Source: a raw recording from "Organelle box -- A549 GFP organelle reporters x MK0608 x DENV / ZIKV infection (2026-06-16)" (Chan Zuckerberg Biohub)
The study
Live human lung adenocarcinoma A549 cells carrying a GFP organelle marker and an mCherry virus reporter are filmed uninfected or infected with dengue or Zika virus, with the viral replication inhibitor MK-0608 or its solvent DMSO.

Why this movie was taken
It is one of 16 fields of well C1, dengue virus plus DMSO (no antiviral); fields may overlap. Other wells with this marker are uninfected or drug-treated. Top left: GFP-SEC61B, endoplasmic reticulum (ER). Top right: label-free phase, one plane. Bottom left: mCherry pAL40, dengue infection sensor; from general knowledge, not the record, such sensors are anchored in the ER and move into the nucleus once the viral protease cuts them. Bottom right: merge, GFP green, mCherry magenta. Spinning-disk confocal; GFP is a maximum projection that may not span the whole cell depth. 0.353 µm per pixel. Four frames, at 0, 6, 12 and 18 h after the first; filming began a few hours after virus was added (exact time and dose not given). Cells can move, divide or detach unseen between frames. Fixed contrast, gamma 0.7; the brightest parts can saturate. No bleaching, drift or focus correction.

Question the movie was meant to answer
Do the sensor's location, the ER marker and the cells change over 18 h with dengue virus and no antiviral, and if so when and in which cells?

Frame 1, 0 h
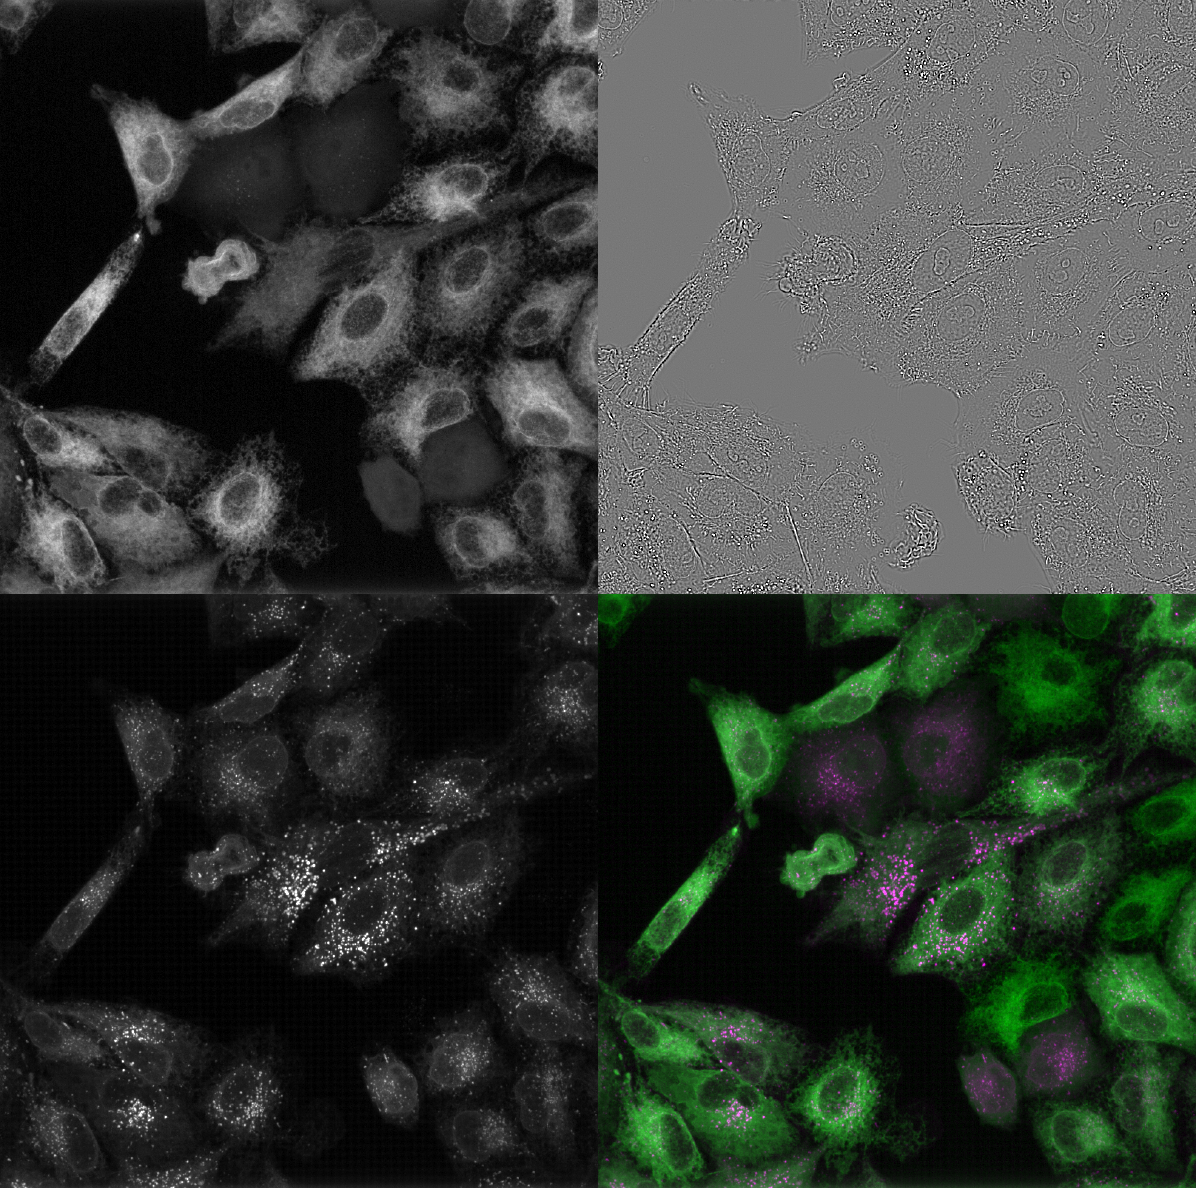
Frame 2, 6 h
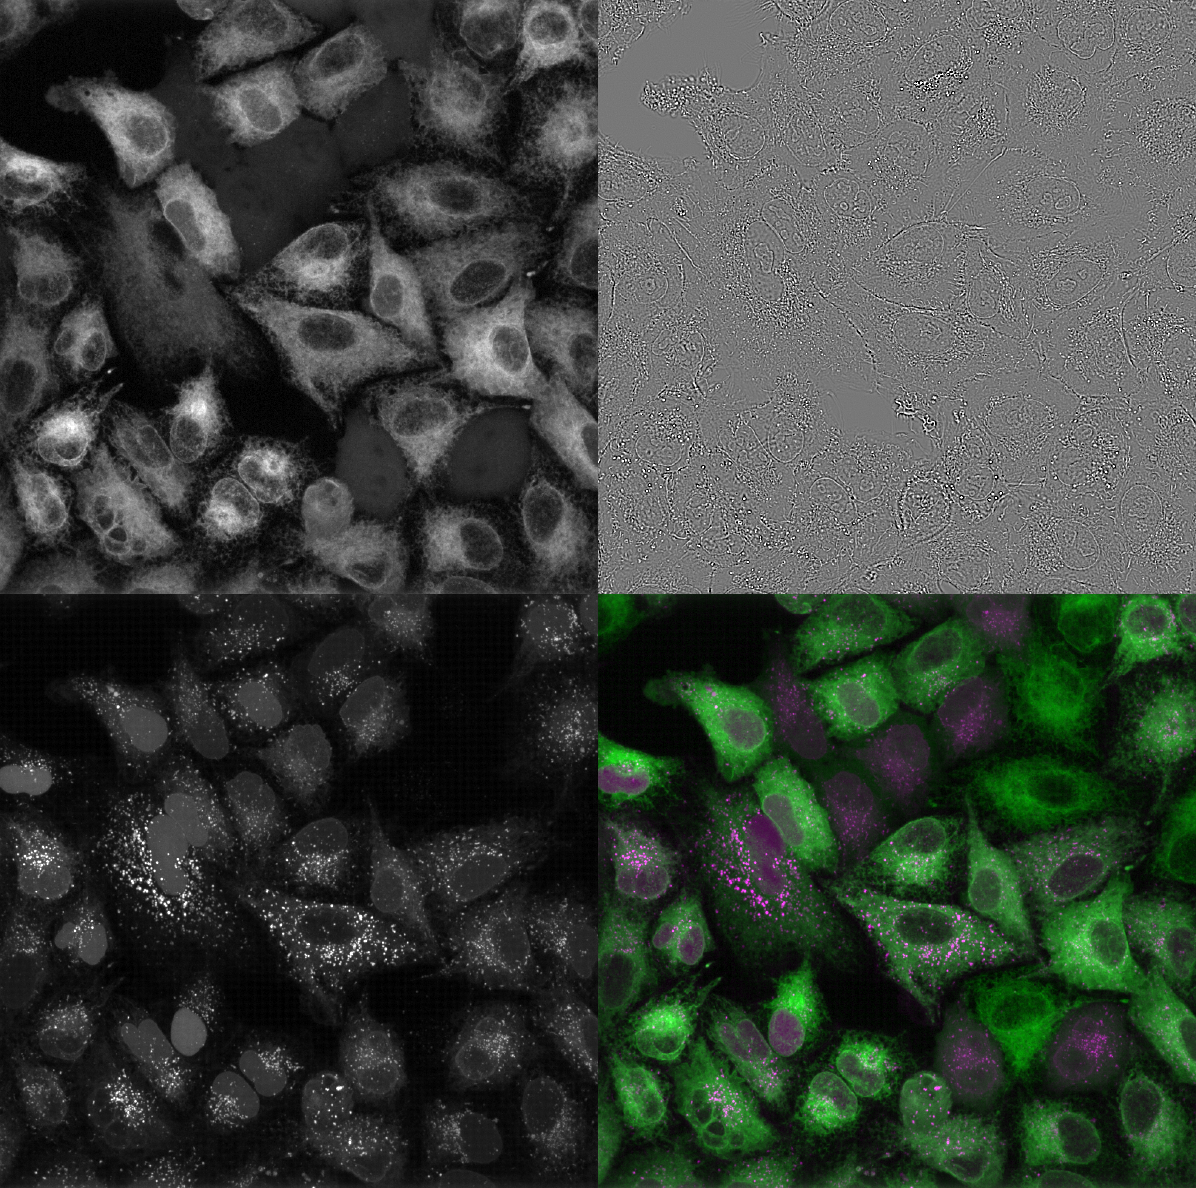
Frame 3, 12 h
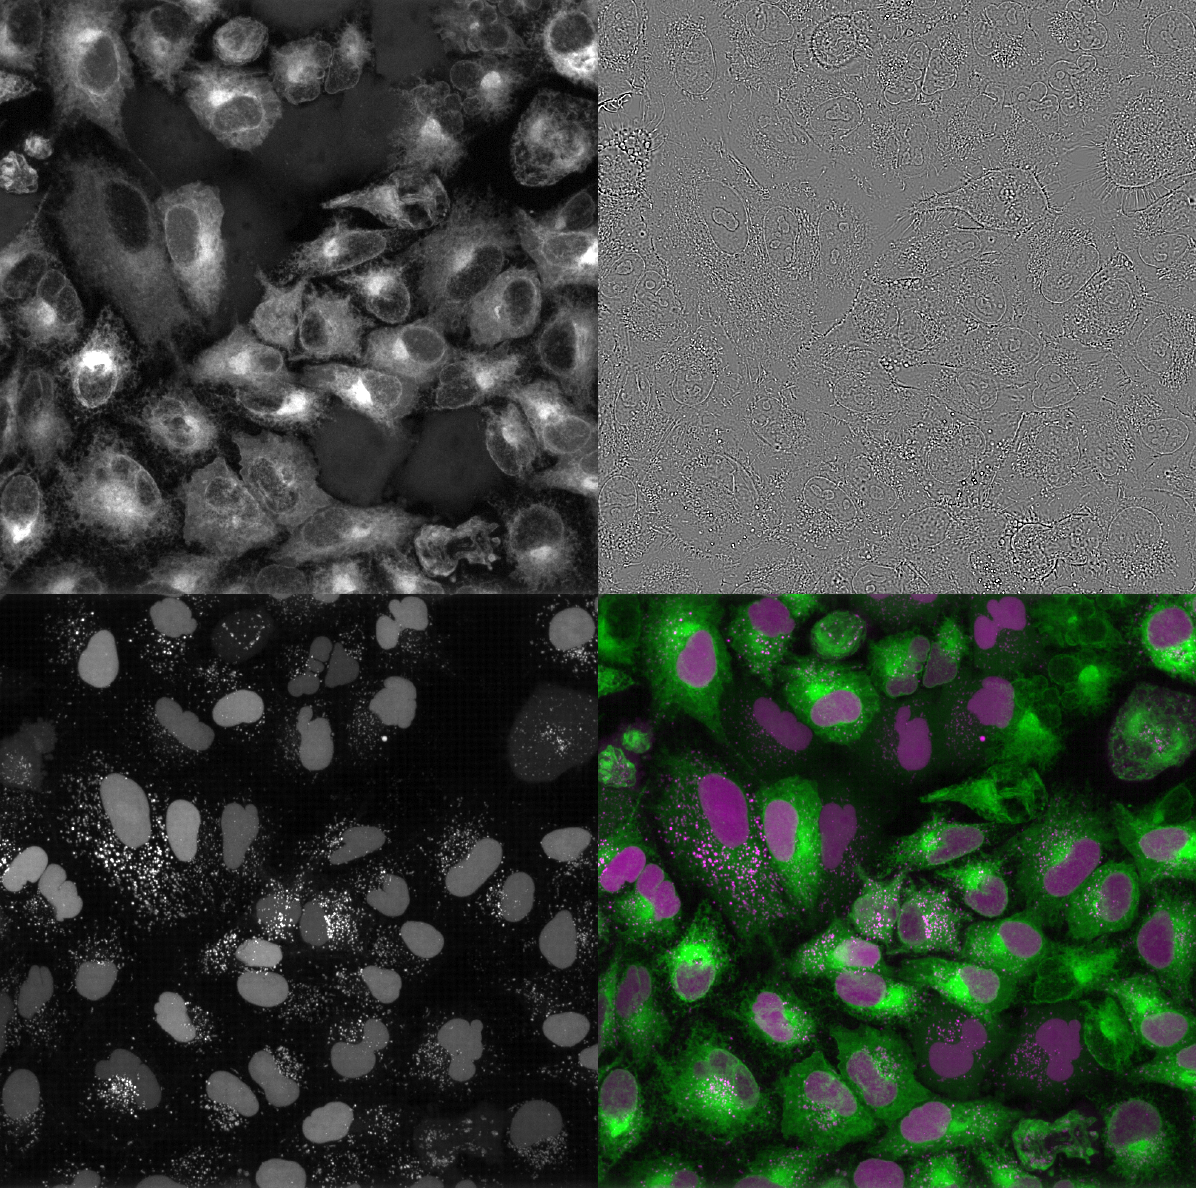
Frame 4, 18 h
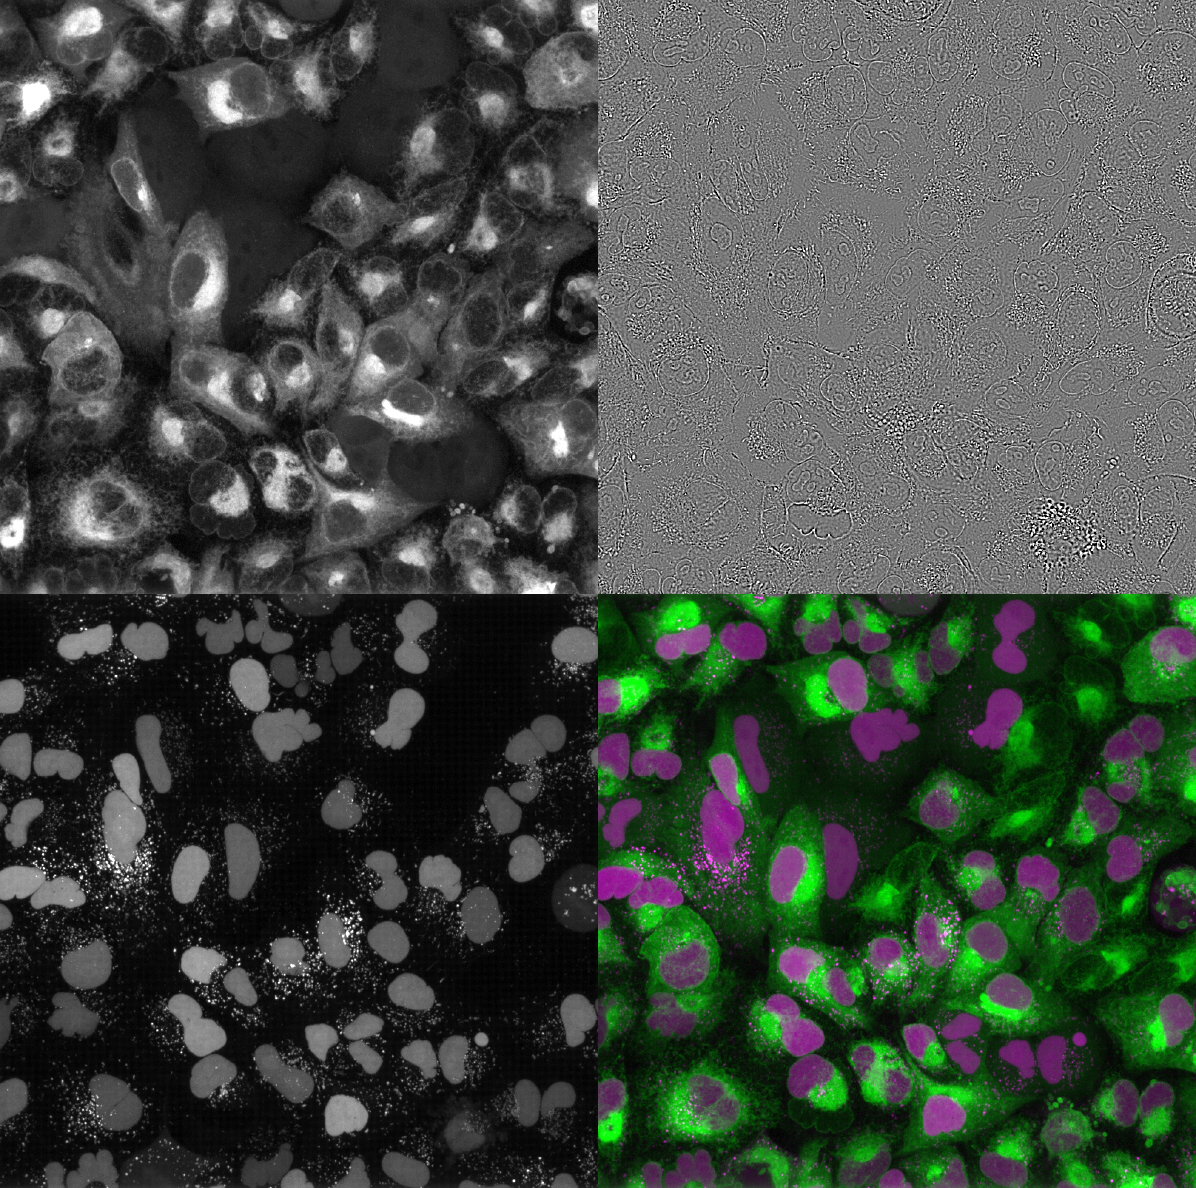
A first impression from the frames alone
Sensor release precedes condensation of ER into a juxtanuclear crescent, including in one trackable cell. Seen: the SEC61B-bright neighbour of the large gap cell appears to stay in place. Its nucleus is weakly filled at 6 h and clearly filled at 12 h while its ER is bright but broad, and by 18 h a dense crescent lies along one side of the nucleus. Across the field, patches are widespread at 12 h and denser and sharper-edged at 18 h. Earlier notes record no comparable rise in uninfected fields. Inference: early protease activity is enough for release, while the ER mass needs further viral RNA or protein accumulation, or a slower host aggregation response.

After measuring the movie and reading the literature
Dengue sensor release can precede ER clumping
In one followed dengue-infected cell, and in some others, the viral-protease sensor began filling the nucleus while the endoplasmic reticulum still looked ordinary, but across all cells at 6 h a fixed order could not be established.

Dengue infection in these lung cells does two visible things: its protease frees a sensor that fills the nucleus, and the endoplasmic reticulum (ER) gathers into a dense mass beside the nucleus. The first reader proposed that release comes first. The two changes are real; a general order is not established.

The test that matters most came out against it. At 6 h, the only time when both changes are in transition, cut-offs set by the highest of 24 uninfected cells give 9 cells with release only, 8 with an ER patch only, 1 with both and 53 with neither. Other cut-offs give anything from 18 versus 3 in favour to 7 versus 19 against. Within each time point the two signals hardly correlate.

What holds is narrower. In the one cell followed, the nucleus carried about 38% of its final sensor at 6 h while its ER was even (98th percentile/median 1.53). The ER was already one-sided at 12 h (2.34), earlier than the reader said, and a bright crescent by 18 h (3.00). All 10 cells with nuclear signal 0.13-0.20 at 6 h lacked a patch, against 20 of 33 with one at 12 h. So release does not require a visible ER mass. Patches rise from 10% of cells to 68% and 76% across three fields of one well, and 0 of 24 uninfected cells have one; this survives smaller measuring discs.

In the single antiviral field opened, release came late, at 12-18 h, and 25 of 26 cells had no patch (checks for images). That suggests separable steps, but these cells match untreated infected cells at 6 h (2.22 versus 2.17, p=0.8), so a delay explains them equally well.

Not tested: the cause. No stain shows viral RNA or protein, and one ER marker cannot separate whole ER from SEC61B. Maximum projection could exaggerate brightness in rounded cells or hide small patches, and frames 6 h apart cannot resolve order in most cells.

The parts are known. FlavER imaged dengue protease release and rising perinuclear ER signal together every 20 min and found them correlated. Live imaging of Zika, with dengue reported alike, shows ER converging into perinuclear replication compartments, and a SEC61beta crescent overlapping dsRNA is described for Zika. No paper comes with this dataset. What may be new is release without an ER mass under a polymerase inhibitor, seen here in one field only.

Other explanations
1. No fixed order: both start together with noise in each readout (about 40%). For: a check and the absent within-time correlation. Against: tracked cell; 7 of 8 late little-released cells lack a patch; MK-0608 field. Some patch-only cells may be normal perinuclear ER: a cut-off at the maximum of 24 controls predicts roughly 2-3 false positives in 71 cells for each readout.
2. Detection sensitivity: a cumulative nuclear reporter is seen earlier than a small ER change (about 35% as contributor). Not excluded.
3. Crowding or time alone (under 5%): uninfected fields crowd without patches.
4. Contraction, early cell death or host stress aggregation of ER (about 15%): cells are smaller with indented nuclei by 18 h; the spread tracked cell also forms a crescent. Not excluded.
5. Image processing: maximum projection could make a thicker rounded cell look brighter beside the nucleus, and could hide small patches. It is applied equally to uninfected cells, which show none, but infected cells may be rounder, so a thickness contribution to the index is not excluded. Gamma was undone; saturation at most 0.45% of pixels; no averaging in time. The 6 h spacing itself prevents resolving order for most cells.
6. SEC61B-GFP redistribution rather than whole ER (not excluded; one marker).
7. MK-0608 as delay rather than uncoupling: at least as likely as uncoupling.

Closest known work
Nearest: PMC9640912 (opened; FlavER, U2OS, DENV). Same: protease-released ER-anchored nuclear reporter and an ER marker in the same living cells, every 20 min; translocation from about 8 hpi, half-maximal about 14 hpi; perinuclear ER signal rises and correlates with reporter. Differs: no lag between release and a compact mass stated in the passages read, no replication inhibitor, luminal KDEL marker. Captions of Figures 7-8 are the closest plots; figures not seen.

PMC10754076 (opened): host ER concentrates into perinuclear 'main replication compartments' in ZIKV, reported also for DENV; NS1-4B suffices; synchronous with vRNA synthesis from 16 hpi. Differs: live imaging in HeLa, no release reporter.

PMC7708840 (passages): dense crescent-shaped central ER with SEC61beta-GFP in ZIKV-infected U87 cells, overlapping dsRNA; fixed, 48 h.

PMC11271582 (passages): inhibitor blocks DENV vesicle-packet formation with little effect on NS4B-precursor cleavage kinetics; different drug and readout.

PMC12336820, PMC4862633: abstracts only.

Left as possibly new: release without an ER mass under MK-0608, in one field.

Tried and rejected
The claim that release precedes condensation in most cells was dropped after the discordance test. Automatic nuclear segmentation at 0 and 6 h and in uninfected fields picked up puncta and was discarded for hand seeds. Field-level p99/median GFP reached 3.7-3.9 in some control fields, so per-cell values were used. Tracking of many cells across 6 h gaps was not attempted. D1_2, A1_3 and others could not be opened within the five-movie limit. SEC61B-dark cells with bright neighbours contaminated the MK-0608 sample (a check crops); a stricter GFP ring filter cut it from 30 to 26 and left the result. Auto-segmentation at 12-18 h excludes unfilled nuclei, so it cannot count patches without release then; only 8 such cells were examined by eye.

